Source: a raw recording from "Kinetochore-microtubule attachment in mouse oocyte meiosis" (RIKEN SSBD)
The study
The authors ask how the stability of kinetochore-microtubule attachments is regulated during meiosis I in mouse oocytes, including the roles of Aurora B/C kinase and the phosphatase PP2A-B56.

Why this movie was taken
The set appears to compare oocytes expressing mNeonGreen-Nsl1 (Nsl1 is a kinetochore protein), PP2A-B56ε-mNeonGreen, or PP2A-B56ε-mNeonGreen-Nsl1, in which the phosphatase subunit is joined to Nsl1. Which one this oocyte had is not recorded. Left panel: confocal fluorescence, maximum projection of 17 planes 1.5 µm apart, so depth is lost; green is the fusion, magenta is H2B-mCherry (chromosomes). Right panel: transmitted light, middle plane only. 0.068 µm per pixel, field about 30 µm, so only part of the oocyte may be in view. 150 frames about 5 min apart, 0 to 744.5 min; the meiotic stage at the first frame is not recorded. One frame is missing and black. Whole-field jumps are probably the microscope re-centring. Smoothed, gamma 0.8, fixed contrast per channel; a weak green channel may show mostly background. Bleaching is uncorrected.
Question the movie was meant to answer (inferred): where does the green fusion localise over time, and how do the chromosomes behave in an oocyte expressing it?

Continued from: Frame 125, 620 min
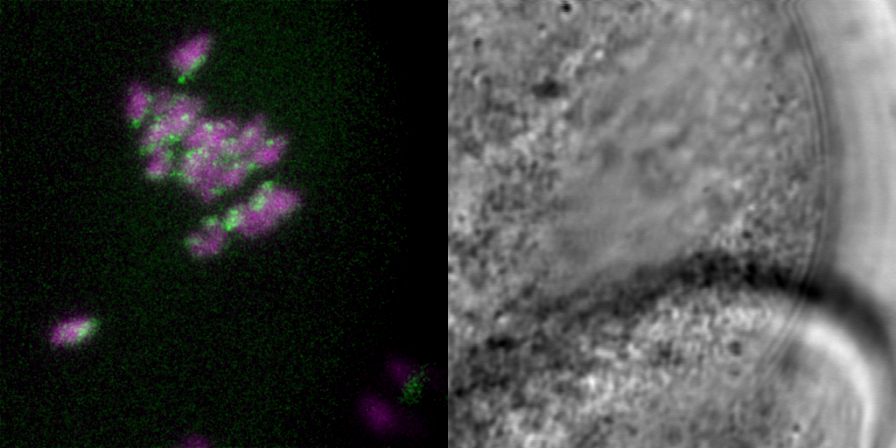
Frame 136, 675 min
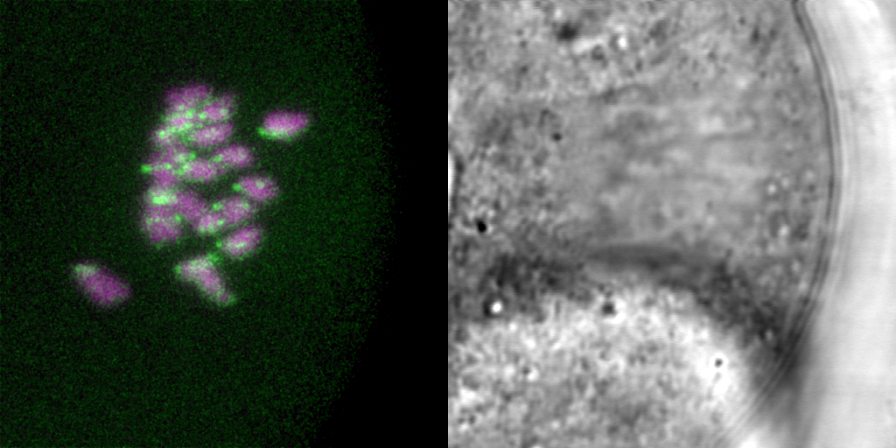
The oocyte has oriented most of its meiosis II chromosomes along one spindle axis without congressing them, much as in meiosis I. From 630 to 655 min the band opened into a parallel array, about 14 µm long and still 9–10 µm wide along that axis at 675 min. Many chromosomes carry close fusion pairs, and sharper streaks parallel to them are probably spindle fibres, so bi-orientation again seems to outpace congression. The compact band at 620 min was therefore transient, or partly a matter of viewing angle.

The array turned about 30° together with the curved cell border, suggesting that the oocyte rolled rather than that the spindle rotated alone.

The end chromosome shifted to one side of the array, its puncta facing inward. The last outlier came closer, from about 11 to 6 µm, but swivelled so that its puncta now point away. This fits mono-orientation toward the nearer pole, though depth changes could contribute.

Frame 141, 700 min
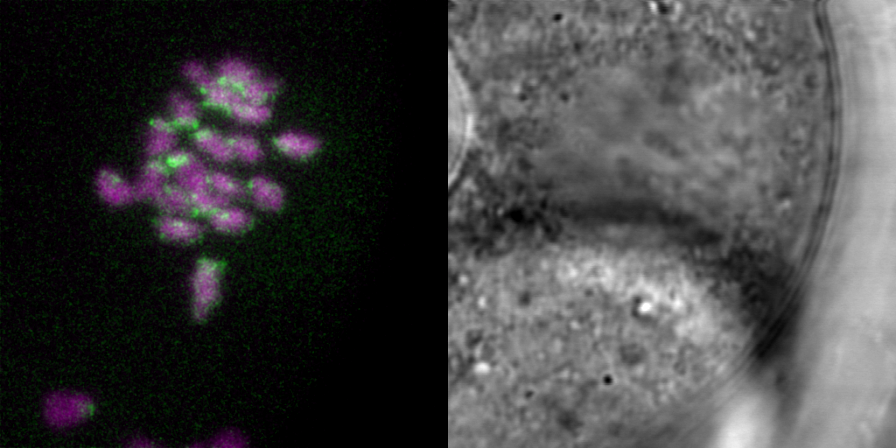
The oocyte is still correcting chromosome positions in meiosis II prometaphase, capturing one outlier while another chromosome slips away. The last outlier closed in from about 6 to 2 µm from its nearest neighbour, touching the array's flank in projection by 700 min. This supports both being in the oocyte and sharing a spindle. Its fusion puncta no longer clearly point away, which could accompany a change of attachment.

At the end nearest the curved cell border, the V-shaped body resolved into two chromosomes by 685 min. One stayed with the array. The other now lies about 4 µm from it, crosswise to most neighbours with its paired puncta facing them, so it is probably not stably bi-oriented.

The remaining chromosomes and spindle streaks turned together by roughly 20°, while the border turned little. Unlike the earlier roll, this suggests spindle rotation, though out-of-plane tilt is possible. The second set's intermittent return beyond the border again fits the polar body.

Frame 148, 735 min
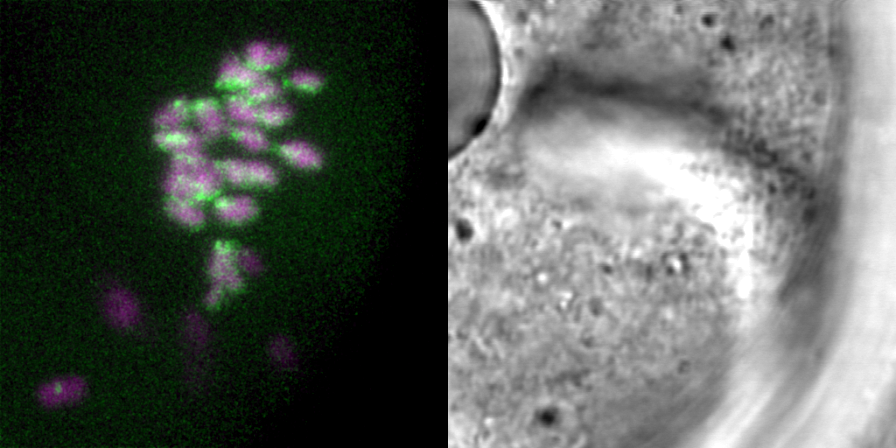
The oocyte has taken its last flank outlier into the meiosis II array, but still has not formed a metaphase plate about 7 h after anaphase I. That chromosome entered between 700 and 710 min and could no longer be told apart by 720 min, so it probably gained attachments to the same spindle. Neighbours mostly keep their shared axis, with fusion puncta still on them. On several chromosomes along the opposite flank, the puncta face inward and the arms outward. The crosswise chromosome stays about 4 µm beyond the array's end with its puncta facing it, so its error, if mono-orientation, is not being corrected quickly.

The probable polar-body set returns as scattered bodies whose arrangement changes from frame to frame, without stable order. Few fusion puncta show on them, through weaker binding or partial imaging. Their return, and the cell border's sweep of about 9 µm across the array without displacing it, suggest a depth change or rolling; the fusion's stronger haze may share that cause.

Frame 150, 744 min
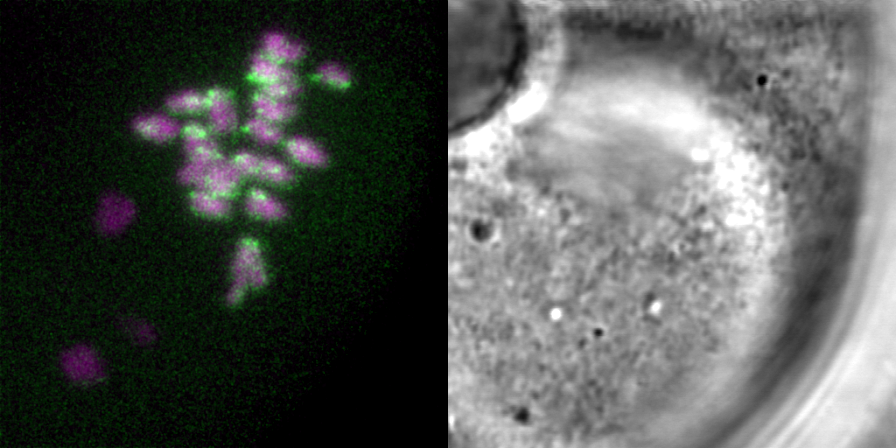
The oocyte ends the recording still in meiosis II prometaphase, its spindle continuing to move chromosomes rather than holding them at a plate. Between 735 and 740 min a chromosome emerged from the flank where the last outlier had entered, and it is still out at 744 min. It may be the same chromosome, so capture was probably less stable than I suggested. The array widened along the spindle axis from about 11 to 15 µm, and a gap opened within it. Unequal or changing pulls on kinetochores would do this, though tilt could contribute.

The chromosome beyond the array's end stays out, its fusion puncta facing inward and its arms splayed away like an inverted V. Sister arms separate this way once arm cohesin is cleaved at anaphase I, leaving cohesion near the centromeres.

Most chromosomes retain fusion puncta. The probable polar-body chromatin shows almost none and keeps rearranging. Failed alignment cannot be blamed on the fusion without the construct's identity and a control oocyte.

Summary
This mouse oocyte began in prophase I, its chromatin wrapped around the nucleolus (0 min). The germinal vesicle broke down between 20 and 25 min, and condensing bivalents spread, probably over an acentrosomal spindle ball, becoming individually visible by 125 min. Some were already stretched between paired puncta. By 225 min most shared an axis, so the spindle had probably become bipolar, yet they formed at best a broad band with outliers at 315 min. Homologues separated between 325 and 330 min, followed by cleavage.

The retained set never formed a nucleus. By about 405 min it was probably in meiosis II prometaphase, its chromosomes untangling and spreading. They gathered loosely at 545 min and into a tighter band at 620 min, reopened by 655–675 min, and were still unaligned at 744 min. In both divisions kinetochores apparently oriented along the spindle more readily than chromosomes congressed. The likely polar-body set disperses and keeps rearranging, but overlap and drift prevent checking whether segregation was equal.

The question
The movie answers partly. The fusion localises mainly to puncta that fit kinetochores. They appear from 5–20 min, lie at opposite bivalent tips by 125 min, dim after anaphase I (340–400 min), and brighten again as close pairs, probably sister kinetochores, in meiosis II (405–744 min). The fusion also covers chromatin transiently at 25 min, and after anaphase it collects between the separating sets, condensing into a bright body (340–405 min). Chromosome behaviour is clear: bivalents individualise, orient and separate without a tight plate (60–330 min), and meiosis II alignment does not last (405–744 min). The movie cannot show whether the fusion causes this, because the construct is unrecorded, microtubules are unlabelled and no control is identified. Another oocyte of the set, with little fusion at kinetochores, also loosens its meiosis II band, so that loosening need not come from the fusion.

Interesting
1. Anaphase I came about 5 h after germinal vesicle breakdown, without full alignment; elsewhere, major securin loss begins only about 6 h after breakdown (PMC8280194). Two other oocytes of the set took about 5.3 and 6.3 h, and a third, with fusion puncta on an ordered band, never entered anaphase in 891 min. Early stabilised attachments may have satisfied the spindle checkpoint here. The timing is clear, the cause a guess. Test with Mad2 imaging, cold-stable microtubules and Nsl1-only controls, including a B56 mutant unable to bind PP2A.

2. The fusion body between the separating sets may be a midbody recruiting B56ε, or an aggregate. A second oocyte of the set makes a similar body after anaphase I, so it is not a single accident, and mouse meiotic midbodies are known to carry a ring and a cap (PMC10654508). Its origin at cleavage is fairly sure, its identity uncertain. Test by staining for MKLP1, Aurora B and PP2A subunits, and by photobleaching for exchange.

3. The retained chromosomes keep bright puncta at 744 min while the probable polar-body set shows almost none. Polar bodies may lose kinetochore proteins or Cdk1 activity. I am moderately sure of the difference, less of the cause, since depth contributes. Test with full-depth imaging, kinetochore staining and a Cdk1 reporter.

